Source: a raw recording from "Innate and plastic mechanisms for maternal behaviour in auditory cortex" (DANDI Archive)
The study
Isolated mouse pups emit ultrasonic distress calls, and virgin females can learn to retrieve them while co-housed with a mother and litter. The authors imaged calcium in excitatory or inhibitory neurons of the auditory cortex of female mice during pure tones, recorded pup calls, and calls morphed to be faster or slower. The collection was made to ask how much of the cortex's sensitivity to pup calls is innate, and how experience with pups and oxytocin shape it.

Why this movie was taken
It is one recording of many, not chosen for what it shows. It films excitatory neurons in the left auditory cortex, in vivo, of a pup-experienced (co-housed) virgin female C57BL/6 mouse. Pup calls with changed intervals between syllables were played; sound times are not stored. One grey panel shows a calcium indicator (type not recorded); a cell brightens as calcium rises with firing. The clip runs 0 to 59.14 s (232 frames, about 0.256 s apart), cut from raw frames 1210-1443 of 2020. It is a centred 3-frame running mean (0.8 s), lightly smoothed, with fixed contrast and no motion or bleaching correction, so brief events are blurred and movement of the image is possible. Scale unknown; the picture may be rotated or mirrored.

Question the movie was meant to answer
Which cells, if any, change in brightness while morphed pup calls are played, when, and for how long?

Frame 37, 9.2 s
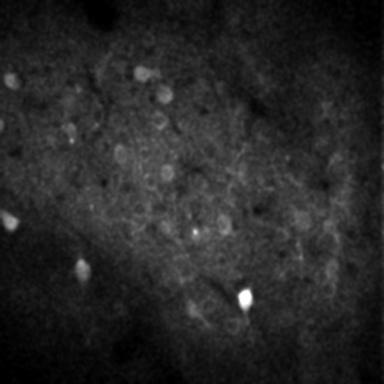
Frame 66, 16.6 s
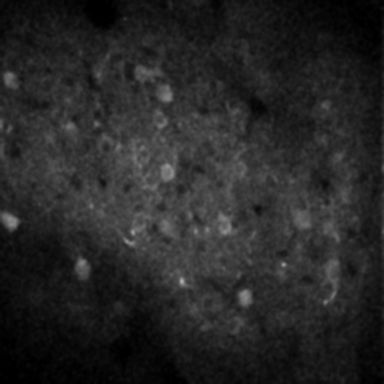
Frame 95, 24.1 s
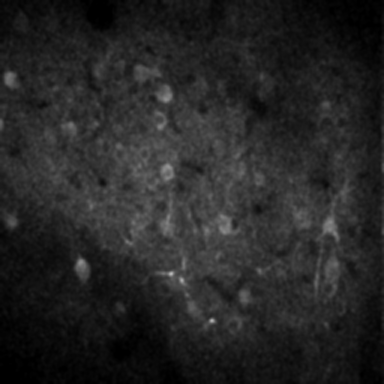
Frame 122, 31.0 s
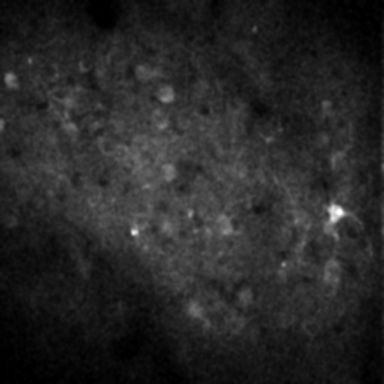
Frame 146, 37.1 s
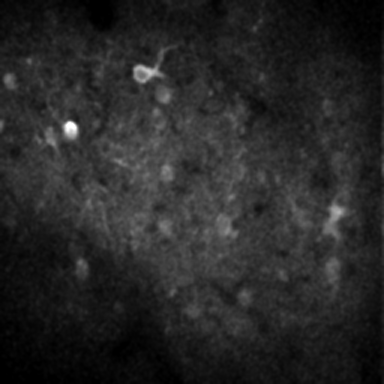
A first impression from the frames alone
One neuron keeps a 10.2 s schedule while the rest of the field does not. Seen: main rises start at about 7.7, 17.9, 28.2, 38.7, 48.4 and 58.6 s, including the weak first one. The spacing is close to 40 imaging frames, so a drive tied to the trial structure is likely. Inference: sound is the simplest drive, but the same timing would fit a response to sound offset, anticipation of a regular trial, or another cue from the rig. It is notable that only one obvious neuron in the field is this reliable across calls whose tempo differs, which would suggest insensitivity of its timing to tempo.

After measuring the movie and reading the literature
One cortical neuron fires at each presumed call
In a mouse that had lived with pups, one auditory-cortex neuron lit up on six of six 10.24-second cycles, probably because a recorded pup call was played then, but the size of its response and once its delay changed from call to call.

Whether sound drives this neuron, and whether tempo matters, cannot be tested here: the files hold no sound times, silent trials or tempo labels.

What is seen is a rhythm. The edge neuron with a tapering dendrite brightens on six of six cycles 40 imaging frames (10.24 s) apart. The brightening fills soma and dendrite in place and decays slowly, as calcium does. Drift is at most 0.6 px, the field median shows no consistent step and a bright neighbour is anticorrelated. The running mean may shift an onset by about a frame, but cannot make a 40-frame period.

The schedule belongs to the experiment. In raw frames the rises start at or just after multiples of 40. In the sibling movie of the same mouse and protocol, the same neuron rises on six of six such moments, so 12 of 12 together. In one of three other mice, EV35, two somata rise on five of five grid trials after local background subtraction. My earlier count of six or seven locked regions there was too generous: most were weak, and the whole field brightened slightly at the same times, either neuropil or a small light change. NV119 and EV84 show no fully locked region, which says nothing about experience.

A pup call is the likeliest driver, at about 83%, by inference. With a different call set this neuron rose on three of six grid times, later than usual, which a constant cue would not predict. Against that, its largest but one event there came five frames before a grid time, and no other region confirmed the grid in that recording, so the comparison is weak.

Tempo insensitivity is not supported. The peak change runs from 0.54 to at least 3.46 and the fourth rise is about 0.5 s late. Two of seven detected events in the main movie fall off the grid.

That one neuron stands out holds under a strict criterion: no other checked soma of 14 steps on more than two of five trials. Under a looser one, five of 88 regions pass at phase 1, and not all were identified, so other partial responders are possible.

The biology is expected. The record's abstract reports responses generalised across call intervals after co-housing; the paper could not be opened. The nearest opened paper, PMC7459331, describes about 5% of neurons responding reliably to a trained sound; PMC5830453 reports similar responses to different pup calls and PMC2214813 sparse sound responses. This is an ordinary sparse, reliable responder. What remains useful is the recovered 40-frame trial clock.

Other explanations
Rig, light or scanner cue at trial start, about 8%: same clock. Against: no consistent field step in the main movie or the sibling, and the neuron skips trials in rec_15980468. For: in EV35 the field mean rises slightly on 5 of 5 grid trials (1.1-2.0 noise units, 1.2-2.1 grey levels). That could be neuropil or a small light change, but the two locked somata survive ring subtraction.
Anticipation of a regular trial, about 4%: the rises start at or near the grid (20% rise at -0.5 to 2.2 frames), but an unknown sound time means a constant lead cannot be excluded.
Sound-offset response, about 4%: if the five numbers are durations of 0.7-1.6 s (inference), offset locking would scatter onsets by about 3.5 frames. Half-rises scatter 0.7 frame on five of six main trials, but 2.6 frames with the late one and 1.6 in the sibling, so a late-syllable contribution stays open.
Chance periodicity or artefact, about 1%: 12 of 12 trials; sibling shift test 0 of 231; drift at most 0.6 px in the main movie and 0.9 px in the sibling; the bright neighbour is anticorrelated, r=-0.32. The 3-frame mean can blur or advance an onset by about one frame and saturation clips the largest peak, but neither averaging nor excerpting can create a 40-frame period.

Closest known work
Nearest opened: PMC7459331 (passages): about 5% of layer 2/3 auditory cortex neurons reliably burst to a trained sound. Same: few, highly reliable cells by two-photon imaging. Differs: operant training with chords or noise, known sound times.
PMC5830453 (opened in passages): neurons respond similarly to all pup calls and mothers' responses are more reliable. Differs: targeted patch recordings, no tempo morphing.
PMC2214813 (opened in passages): under 5% of neurons well driven by any sound in awake rats. Same: sparseness. Differs: species, electrodes.
PMC8387235 (opened in passages): same laboratory, co-housed virgins, photometry and PVN units.
PMC13321355 (opened in passages): brain-wide responses to calls; cites the source for cortical plasticity.
PMC7677212 (source, could not be opened; abstract through the record): responses generalised across tempo.
Left as new: only one example cell without stimulus labels, and the 40-frame trial clock recovered from the raw files.

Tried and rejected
My first count of 6-7 locked regions in EV35 is narrowed: ring subtraction leaves two clear somata of ten spots tested, most of the others are weak, and the field mean also rises. EV35 drifts up to 3.1 px and image shift at grid times is 0.39-0.75 px against a median of 0.43 elsewhere, so weak spots there may be movement. Pooled onsets in the main movie show no 40-frame locking (resultant 0.05, best fold 42), while the same fold measure gives exactly 40 in EV35. In the sibling the period scan peaks at 41 (0.123), with 40 second (0.107). Under the looser criterion the sibling has 2 ROIs at each of phases 0-3 but 4 at phase 23, so that criterion has false positives. If tempos cycled in a fixed order of five, trials 31 and 36 (0.54 against at least 2.42) and sibling trials 23 and 28 (0.66 against 2.26) would share a tempo; so order is shuffled or variability is large. Searches found no open paper with this imaging.

